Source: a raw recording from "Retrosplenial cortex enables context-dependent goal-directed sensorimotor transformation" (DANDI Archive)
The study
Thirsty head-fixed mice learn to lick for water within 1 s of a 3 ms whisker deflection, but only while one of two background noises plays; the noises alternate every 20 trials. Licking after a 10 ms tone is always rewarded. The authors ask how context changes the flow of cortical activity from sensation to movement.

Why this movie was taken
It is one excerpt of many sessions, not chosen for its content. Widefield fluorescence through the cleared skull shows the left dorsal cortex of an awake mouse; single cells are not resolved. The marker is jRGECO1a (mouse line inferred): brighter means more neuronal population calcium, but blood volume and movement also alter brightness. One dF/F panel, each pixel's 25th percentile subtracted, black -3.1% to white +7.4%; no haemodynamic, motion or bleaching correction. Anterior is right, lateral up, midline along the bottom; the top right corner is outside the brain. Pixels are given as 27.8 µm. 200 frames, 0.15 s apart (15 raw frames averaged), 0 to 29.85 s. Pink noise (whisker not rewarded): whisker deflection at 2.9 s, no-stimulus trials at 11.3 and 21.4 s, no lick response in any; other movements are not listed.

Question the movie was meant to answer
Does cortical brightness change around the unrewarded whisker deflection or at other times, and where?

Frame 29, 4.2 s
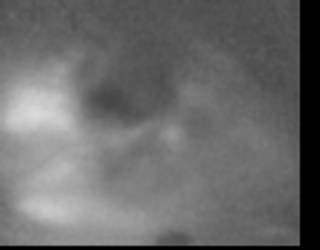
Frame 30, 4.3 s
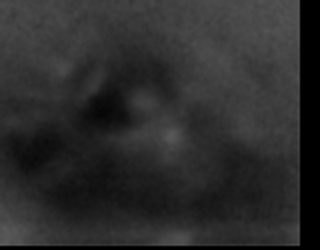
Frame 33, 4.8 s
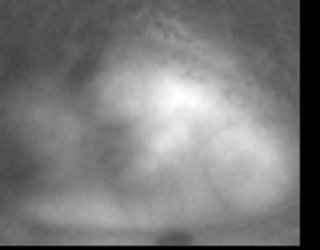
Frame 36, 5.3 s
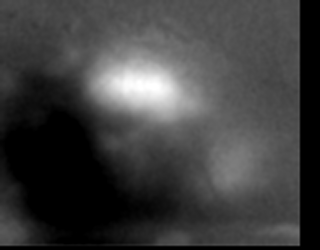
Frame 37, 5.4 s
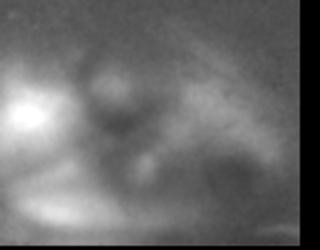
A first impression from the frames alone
The frontal partner appears to shift with the somatosensory focus, as if matched points of two linked maps were being recruited. Seen: when the burst is centred on probable barrel cortex (3.3, 10.2 s), the frontal site is relatively posterior and medial. When the burst lies further anterior or includes an anterior focus (7.7, 13.5, 17.6 s), the frontal site lies further anterior and lateral. Established: somatosensory and motor cortex are topographically connected. Inference: the pair may not be one fixed barrel-to-whisker-motor couple but a family of matched locations, so one frontal region of interest would mix whisker and neighbouring body-part circuits. Positions were judged by eye from a few events.

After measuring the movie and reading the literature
Sensory and motor hotspots move as mirrored partners
In five of five calcium recordings from four mice, moving the point followed in touch cortex moved its correlated spot in frontal cortex, step by step, in the mirror-image way the same laboratory has already published; what drives the match was not tested.

First, what is missing. Nothing here tests cause or direction: frames are 150 ms averages, nothing was stimulated except one whisker, and there is one calcium-insensitive control. That control also shows a trend of the same sign, and the event-by-event test failed in three of the four other calcium movies.

The observation itself holds, with a correction. At 7.7, 13.5 and 17.6 s the frontal partner is 0.7-1.0 mm more lateral than at 3.3 and 10.2 s, in 3 of 3 cases; it is clearly further anterior in only 1 of 3.

Single-frame peaks are noisy, so I relied on seed correlation after removing broad and slow signals. As an S1 seed steps forward, the frontal island steps laterally in 5 of 5 calcium movies from four mice, never more than 8 px at a time, with slopes from -0.57 to -0.72. All 15 movie-thirds have the same sign, and the shift survives removal of the strongest fifth of frames. In tdTomato the partner jumps by up to 38 px between fixed vessel-like fragments, with thirds that disagree. So movement and blood can mimic the sign but did not mimic the smooth, stable shift in the one control.

A single frontal site is excluded by simulation. For two blended sites, eight simulated versions all jump by 26-38 px. My earlier argument from partial correlation was too strong: a pooled-drive two-site model also leaves a residual partner, though at an end of the path rather than its middle. Three or more discrete sites are less well excluded, and the anterior-posterior frontal coordinate moves in jumps in two movies. Baseline subtraction and enlargement cannot produce the shift; frame averaging can merge successive events and hides order.

The two-axis fit is a mirror reflection in all five movies, although the lateral-S1 to anterior-frontal arm is weak in this movie (R2 0.27). Liu et al. 2024 (PMC11469677), opened, report that reflection from axons and from optogenetic stimulation with the same indicator, at about half scale. What may be left as new is the readout from 30 s of ongoing activity and the second axis; the nearest spontaneous-activity papers could not be opened.

Seen: matched, shifting covariation. Inferred: linked maps. Untested: axons versus thalamus versus movement, and whether anterior partners are jaw or forelimb. The warning about one frontal region mixing circuits is only partly borne out: a 1 mm disc mainly follows posterior S1 in 4 of 5 movies. The source paper plots fixed-seed maps only, as far as the passages read show.

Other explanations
1. One fixed frontal site: simulated site stays within 4 px. <3%.
2. Two fixed frontal sites blended by blur. For: event positions fit two groups better than one (BIC 331 vs 350). The partial-correlation test does NOT exclude it: if the two sites are driven by pooled S1, simulation gives a residual partner with r 0.56-0.59. Against: in 8 of 8 simulated versions (blur sigma 11-28 px, point or pooled drive) the partner jumps 26-38 px, whereas real steps are <=8 px; residual partner lies mid-path in 5 of 5 movies, but at an end or window edge in the simulations. Several (three or more) discrete sites are less well excluded. ~10% together.
3. Blood, movement or vessel artefact. For: tdTomato shows a same-sign trend. Against: it jumps, is not stable over thirds, and the two-axis fit is poor (R2 0.01, 0.44). One control animal only; no haemodynamic correction. ~3%.
4. PROCESSING. 25th-percentile subtraction is a constant per pixel and 2x enlargement only interpolates, so neither can create a time-locked moving partner. Averaging 15 frames (150 ms) can merge successive events and hides order; it could make sequential activation look simultaneous, but merging two sites predicts jumps, as simulated. Excerpting 30 s could favour few events; thirds and weak-frame tests argue against that. My filters gave no island without coupling.
5. Shared movement or thalamic drive of matched maps: compatible, not separable.

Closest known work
PMC11469677 (Liu et al. 2024, opened), nearest known: axon tracing, and optogenetic stimulation with jRGECO1a widefield imaging in awake mice. More lateral somatosensory sites give more anterior motor hotspots, functional slopes 0.46-0.66 in four significant classes, 'map reflected along the axis from anterolateral to posteromedial', about half scale. Same: reflection, axis, rough scale, indicator. Differs: evoked, and fitted only along mediolateral S1; here ongoing activity and mainly the anterior-S1 to lateral-frontal axis. It cites Ferezou 2007, Matyas 2010 and Mao 2011 for whisker somatotopy in frontal cortex (seen only as cited).
PMC5438099 (passages opened): barrel-motor spontaneous correlation, seeds adjusted for possible topography of connections.
Not openable: PMC6608481 Vanni & Murphy 2014 (probable nearest spontaneous precedent by title), PMC3928052 Mohajerani 2013, PMC3304170 Lim 2012.
Left as new at most: the readout from 30 s of ongoing activity and a slope for the second axis.

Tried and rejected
- Global-signal regression before seeding: worked in the main movie only; broad anterior signal pinned the peak at the window edge elsewhere.
- Single-frame peak pairs: pass in 2 of 5 calcium movies; tdTomato gave rho -0.47, p 0.09, so not specific.
- Slope-only shift null: not discriminating. Joint null is 0 of 177 in all calcium movies but also in tdTomato, so it shows coupling, not calcium specificity.
- Partial correlation as proof against two sites: withdrawn after a check.
- Seeds outside S1: mostly weak, but medial seeds (120-150,160) had r 0.50-0.66 with a nearly fixed medial frontal point in 3 of 5 movies: a fixed pair does exist elsewhere and the method shows it as fixed.
- Fixed frontal disc at nominal whisker-motor point, 1 mm diameter: followed posterior S1 and fell to about zero or below anteriorly in 4 of 5 movies; negative throughout in PB173's other session. Registration approximate.

